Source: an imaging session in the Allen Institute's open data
# A thin band of fast-motion cells in the visual cortex of a running mouse

When stripes race across a screen at 375 degrees per second, the primary visual cortex (V1) of this mouse on the whole grows quieter. Averaged over directions, three times as many neurons are suppressed as are excited. In one thin band, a large minority does the opposite. At 204 and 244 µm below the surface, a quarter of the neurons prefer very fast gratings, against one in twenty just above. Fifty neurons from the top of this band report the direction of the fastest grating correctly on 93% of trials. Fifty neurons from 40 µm higher manage 34%. Directly beneath the band lies the tissue that dims most.

The same column holds a second surprise. After its first second, a grating of only 5% contrast keeps the population more active than one of 80%, and largely different cells lead the two responses. In this animal, which ran almost without pause, a stronger stimulus mainly changed which neurons were active, and when.

## The circuit and the experiment

Signals from the retina pass through the thalamus and enter V1 chiefly in layer 4 and lower layer 3. From there they spread up to layer 2/3 and down to layer 5. Layer 1, at the surface, holds a sparse population of inhibitory neurons. Inhibitory cells throughout the column set how strongly their neighbours respond. Those containing somatostatin inhibit pyramidal cells, and those containing the peptide VIP inhibit the somatostatin cells.

The mouse was a five-month-old male whose excitatory and inhibitory neurons both made the calcium indicator jGCaMP8s. The indicator was tethered to ribosomes, which concentrates it in cell bodies (Grødem et al., 2023, Nature Communications). A two-photon microscope followed 2,267 neurons for about an hour, nearly 11 times a second, in eight stacked planes 400 µm wide and 41 to 324 µm deep.

Layers can only be inferred. The top plane has the scattered cells of layer 1, and the next three probably cover layer 2/3. Cell bodies in the deepest plane are about 40% larger in area than those just above, which hints at the start of layer 5. If so, the planes from 204 to 282 µm span the bottom of layer 3 and layer 4.

The mouse had no task. It watched 1,093 drifting gratings in eight directions, each lasting two seconds and followed by one second of grey, along with 27 blank trials. In two blocks, contrast varied from 5% to 80% while the stripes drifted at one cycle per second (1 Hz). In two others, contrast stayed at 80% and the drift rate varied from 1 to 15 Hz, or 25 to 375 degrees per second. Six minutes of grey screen divided the session. The logged stimulus times lagged the responses by one second throughout, and all timings here allow for that.

The mouse ran for 95% of the time, at a median of 28 cm/s. Response sizes are percentage changes in fluorescence, only roughly comparable between planes.

## Fast motion has its own depth

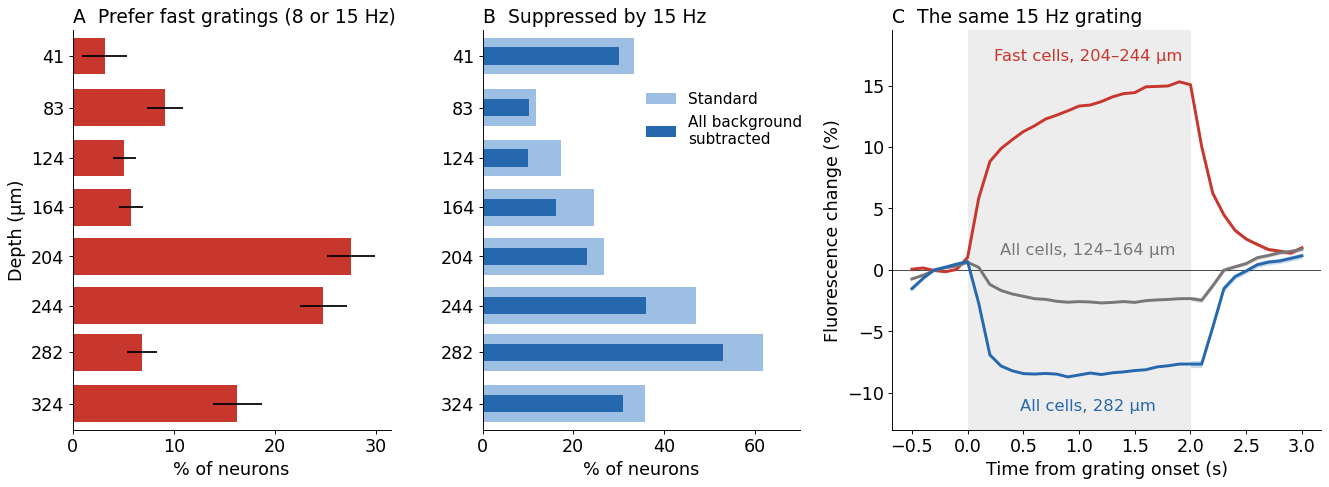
In the blocks that varied drift rate, 54% of neurons were reliably driven by at least one grating, compared with about 1% when trials were mismatched. Slow drift was the commonest preference: 40% of driven cells responded best at 1 Hz. But 304 neurons responded best at 8 or 15 Hz, and these fast cells were concentrated in depth (panel A).

They made up 26% of all neurons at 204 and 244 µm, 5% at 124 and 164 µm, and 7% at 282 µm. The upper edge was abrupt. At 164 µm, 6 of 364 neurons preferred 15 Hz. At 204 µm, 63 of 345 did. The band had no monopoly, since fast cells also made up 16% of the deepest plane and 9% of the plane at 83 µm. Within the band they were mixed among slow cells and formed no horizontal patches.

Fast cells in the band were selective. The typical one gave no response to stripes at right angles to its preferred orientation. Only the fastest cared little about which way the stripes moved. On a scale where 0 means equal responses to opposite directions and 1 means a response to only one, cells preferring 15 Hz scored a median of 0.20, those preferring 8 Hz 0.67, and their slower neighbours 0.77. The screen may contribute, since at 15 Hz the stripes jump a quarter of a cycle with each frame. Cells preferring 15 Hz gave only about a sixth of their best response at 1 Hz, so an experiment using slow gratings would largely overlook them.

The band appeared in both blocks, half an hour apart, among dim and bright cells alike, and when only running trials were counted. It was not simply the most responsive tissue: counting driven cells alone, 39% were fast in the band and 11% above it. Nor was it a shared glow, because the tissue around a fast cell typically brightened by only 3% as much as the cell itself.

Other work shows that mouse V1 prefers slower drift than its thalamic input, with a median optimum near 3 Hz under anaesthesia (Camillo et al., 2020, Frontiers in Neuroscience). One explanation of the band is that its cells receive fast thalamic signals directly, and that those signals weaken on the way up to layer 2/3. That does not explain the scarcity of fast cells at 282 µm, which should also receive thalamic input. A fast thalamic channel ending at one particular depth would explain it, but this is a guess.

## Fast motion turns cells down, most visibly beneath the band

Averaged over directions, a 1 Hz grating excited 24% of all neurons and suppressed 7%. At 15 Hz the balance reversed, to 10% excited and 32% suppressed. Suppressed here means that a cell fell below both its level just before the grating and its behaviour on blank trials. Even in the band, suppressed cells matched excited ones at 204 µm (27% and 26%) and outnumbered them at 244 µm (47% and 17%).

Suppression peaked at 282 µm, where 62% of neurons were suppressed and 5% excited (panel B). The average cell there brightened by 1.9% at 1 Hz and 0.6% at 4 Hz, then dimmed by 4.5% at 8 Hz and 8.2% at 15 Hz. The plane dimmed on every one of the 110 presentations at 15 Hz. The fall was half complete in about 0.12 seconds, held for as long as the grating lasted, and was half undone about 0.2 seconds after it ended (panel C). That is probably too quick for a change in blood vessels.

The background dimmed as well, but cell bodies dimmed more than twice as much, and 53% remained suppressed after the entire local background was subtracted. Firing inferred from calcium transients fell by about three quarters at 282 µm. In proportion it fell nearly as far, by about 70%, at 124 and 164 µm. The deeper plane probably stands out because it has most to lose: during the long grey period its inferred firing was two to three times theirs.

A candidate source of that resting activity is known. Thalamic neurons send layer 4 a rhythmic drive near 60 Hz that grows with light and running and shrinks with contrast (Saleem et al., 2017, Neuron). Fast gratings might interrupt this drive while supplying nothing the cells are tuned to. Alternatively, the fast band might recruit inhibition onto the cells above and below. The recording cannot separate the two. The suppression did not depend on running, since it was at least as deep on the 14 fast trials when the mouse had stopped or nearly stopped.

## How many cells carry the direction of motion

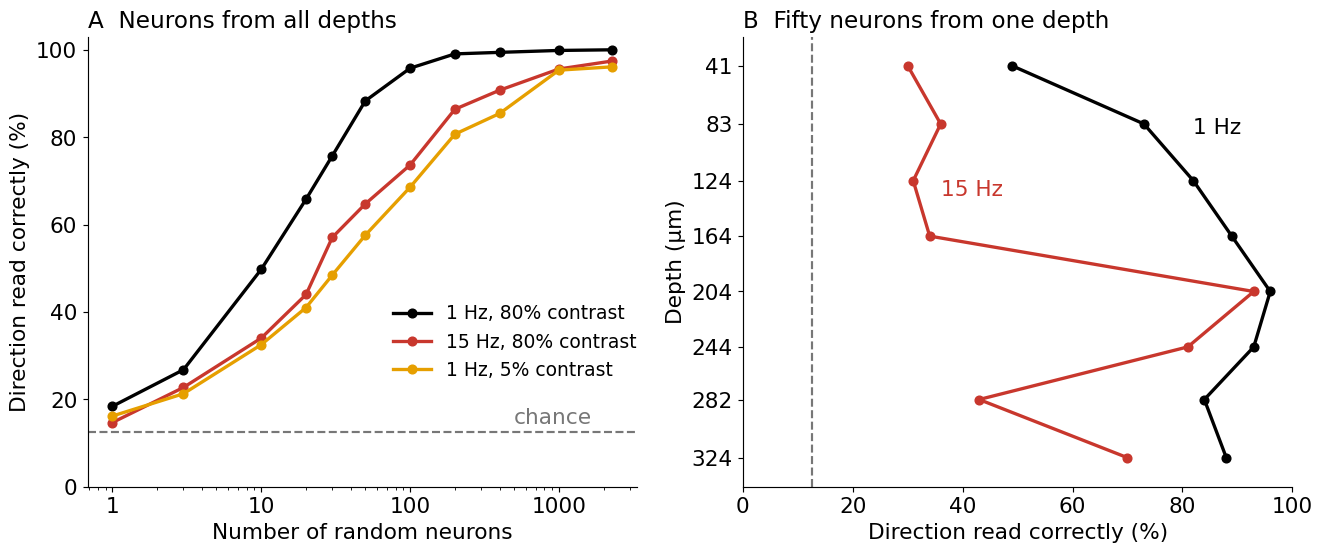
Slow, strong gratings were represented with great redundancy. A linear readout tested on new trials identified which of eight directions had been shown 50% of the time from 10 random neurons, 88% from 50 and 96% from 100 (panel A). Chance is 12.5%, and the mouse's running alone gave only 14–17%. Harder stimuli took several times as many cells. Two hundred neurons gave 81% at 5% contrast and 86% at 15 Hz, and the whole population gave 96% and 97%.

For slow gratings, depth mattered little. Fifty cells from any plane between 124 and 324 µm gave 82–96%. For 15 Hz it mattered greatly (panel B). Fifty cells gave 31–36% in the three planes of layer 2/3, 93% at 204 µm, 81% at 244 µm, 43% at 282 µm and 70% at 324 µm. Reading activity levels, rather than changes from the preceding grey, raised layer 2/3 to 47–60% and 282 µm to 79%, with the band still ahead at 97–98%.

The fast signal is thinly spread in layer 2/3 but not absent, since its thousand or so cells together gave 82%. A good deal is present in the deepest plane, whose cells could receive it from the band or directly from the thalamus.

## Faint gratings recruit their own cells

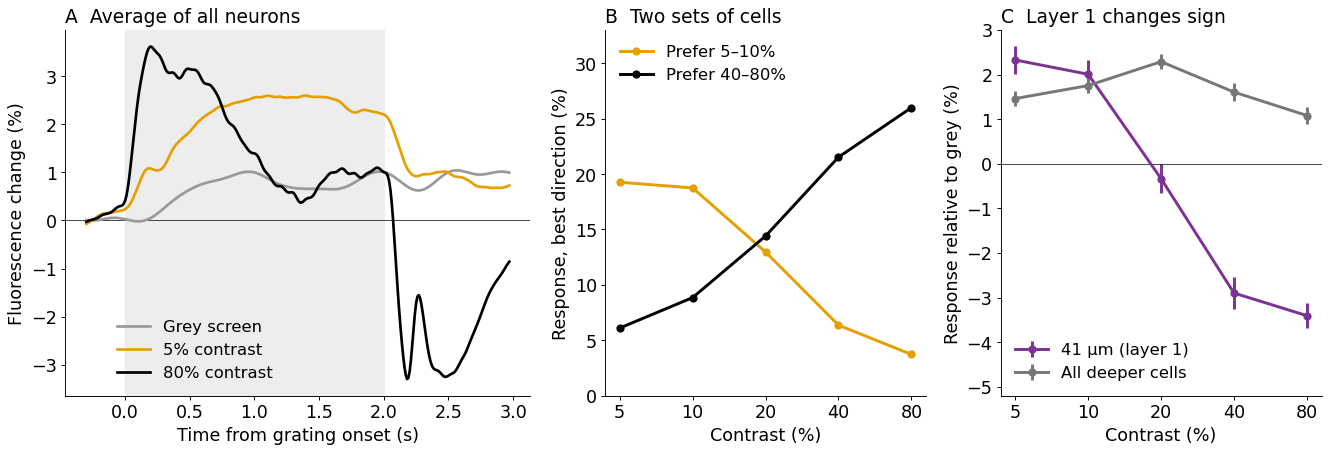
For the first moments of a grating, the population behaved as expected. Between 0.1 and 0.4 seconds, its mean response above the grey-screen level rose with contrast, from 1.0% at 5% contrast to 2.9% at 80%. Then the order reversed (panel A). During the last second of the grating, 5% contrast held the population 1.7% above grey, while 80% contrast held it only 0.1% above. The reversal occurred in both contrast blocks. Over the whole presentation, 20% contrast was the most effective, and 5% and 80% did not differ reliably.

The flat average at high contrast concealed strong responses in tuned cells, offset by suppression in others. Of the 1,147 neurons driven in these blocks, 67% preferred 40% or 80% contrast, and 17% preferred 5% or 10%. On trials not used to identify them, cells with a low-contrast preference brightened by 19% at the lowest contrast and by 4% at the highest (panel B). They made up 14–19% of driven cells in every plane below the top one. More than half preferred motion within 45 degrees of front-to-back (assuming the usual screen layout), the way the world flows past a running mouse. Among high-contrast cells that figure was 38%, the chance level.

Of the 100 neurons that brightened most for a given direction at 5% contrast, only 24 on average were among the top 100 at 80%. Repeating the same contrast retained 56 at 5% and 75 at 80%, so noise accounts for only part of the turnover. Yet the two codes were compatible. Once each contrast's average activity was set aside, a readout trained at 80% identified the direction of 5% gratings on 91% of trials. The leading cells changed, while enough others kept their preferences to preserve the message.

This broadly agrees with Millman et al. (2020, eLife). They found that VIP cells respond to faint front-to-back motion, that somatostatin cells respond to high contrast, and that layer 2/3 pyramidal cells as a group respond more to low contrast than to high. Their low-contrast cells thinned out with depth, a decline barely evident here. In their model, VIP cells release the circuit from inhibition when input is weak. The timing seen here fits an inhibition that builds over the first second of a strong grating, although adaptation of the input could contribute.

## Layer 1 changes sign near 20% contrast

The 63 neurons of the top plane showed the low-contrast preference in its purest form (panel C). Relative to grey, they brightened on average by 2.3% at 5% contrast, barely changed at 20%, and dimmed by 3.4% at 80%. Fourteen mostly bright cells supplied four fifths of that swing. Thirty-two responded significantly more to the faintest grating than to the strongest, and only one did the reverse. In the deeper planes those two groups were equally common, at 24% each. At low contrast, front-to-back motion was again the most effective direction.

These cells are presumably mostly inhibitory, although their types were not identified and a few may belong to the top of layer 2. Genetically identified neurogliaform cells of layer 1 also prefer low contrast (Huang et al., 2024, a Research Square preprint). A plausible mechanism is that somatostatin cells, whose axons climb into layer 1, switch them off as contrast rises. If that is right, the upper dendrites of pyramidal cells remain inhibited at both ends of the contrast range, by layer 1 cells when the scene is faint and by somatostatin cells when it is strong.

## The end of a strong grating leaves a trough

The disappearance of a slow, high-contrast grating moved the population as much as its arrival did. Mean fluorescence dropped to 3.5% below its pre-grating level at 0.18 seconds after the end. It rebounded partly at 0.26 seconds and sank again to a second low near 0.45 seconds (the black trace in panel A above). The double dip appeared in all four blocks, and the population fell below its starting level on 92% of 225 trials. Running speed did not change at that moment.

During the trough, 23% of neurons were significantly below both their starting level and blank trials, or 15% with all background subtracted, and only 4% were above. The affected share was 13–20% in the planes down to 204 µm and 32–40% in the deeper ones. After a 5% grating, a single cell qualified.

Some of this was suppression lingering from the grating. But cells with no net response and no preferred direction also dipped, by 2.2%, so fatigue from a cell's own firing is unlikely to be the whole cause. A reasonable guess is that the first dip is a burst of inhibition triggered by the change on the screen, and that the second reflects thalamic input recovering from adaptation. In either case, the cortex has not returned to rest by the end of the one second of grey.

## Running nearly doubles responses and divides the cells

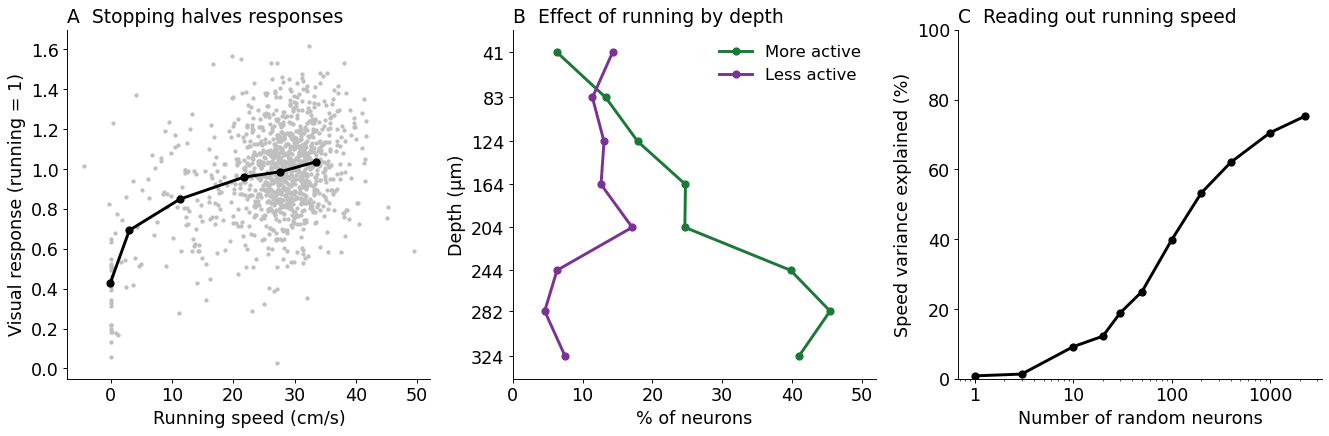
The mouse moved at less than 5 cm/s on only 44 trials, spread over 19 pauses. On those trials, responses to effective gratings were 52% of their running size, with a 95% interval of 40–64%. Most of the change occurred between standing and walking, and faster running added little (panel A). Fast cells in the band behaved much like the rest, falling to 62%.

Individual neurons differed in their overall level of activity. With the stimulus accounted for, 29% were more active during running and 11% were less active, where chance would give 1% each. With all background subtracted, the figures were 22% and 10%. The effect on each cell was moderately consistent between the two halves of the session, with a correlation of 0.56.

The balance shifted with depth (panel B). In the top three planes, running raised activity in 15% of cells and lowered it in 13%. In the bottom three, it raised 42% and lowered 6%. During the long grey period, which held only half a minute of pauses, cells tended to keep the sign of their running effect, but the depth gradient was absent. The deep advantage may therefore be an amplification of visual input. Running is known to alter responses already in the thalamus, and its effects on cortical cell types depend on whether there is anything to see (Pakan et al., 2016, eLife).

The population also carried running speed. One hundred random neurons explained 40% of the second-to-second variation in speed in held-out stretches of the session, and the whole population explained 75% (panel C). Without a pupil measurement, running cannot be separated from arousal, and small movements of the brain may contribute.

## What one column can show

These are measurements from one site in one mouse on one day. The band's thickness is known only roughly: it includes two planes 40 µm apart and excludes two that are about 120 µm apart. The focus drifted by 9–13 µm during the hour, and separate laser beams scanned the upper and lower four planes, so the gap at the band's upper edge is approximate. All gratings had the same stripe width, so a preference for speed cannot be told from a preference for rapid alternation of light and dark.

The low-contrast cells and the gain from running have clear precedents. The band that encodes fast motion, between layers that are on average turned down by it, is the result that most needs a second animal. If it holds, neurons only about 40 µm apart in depth are reporting quite different ranges of motion.

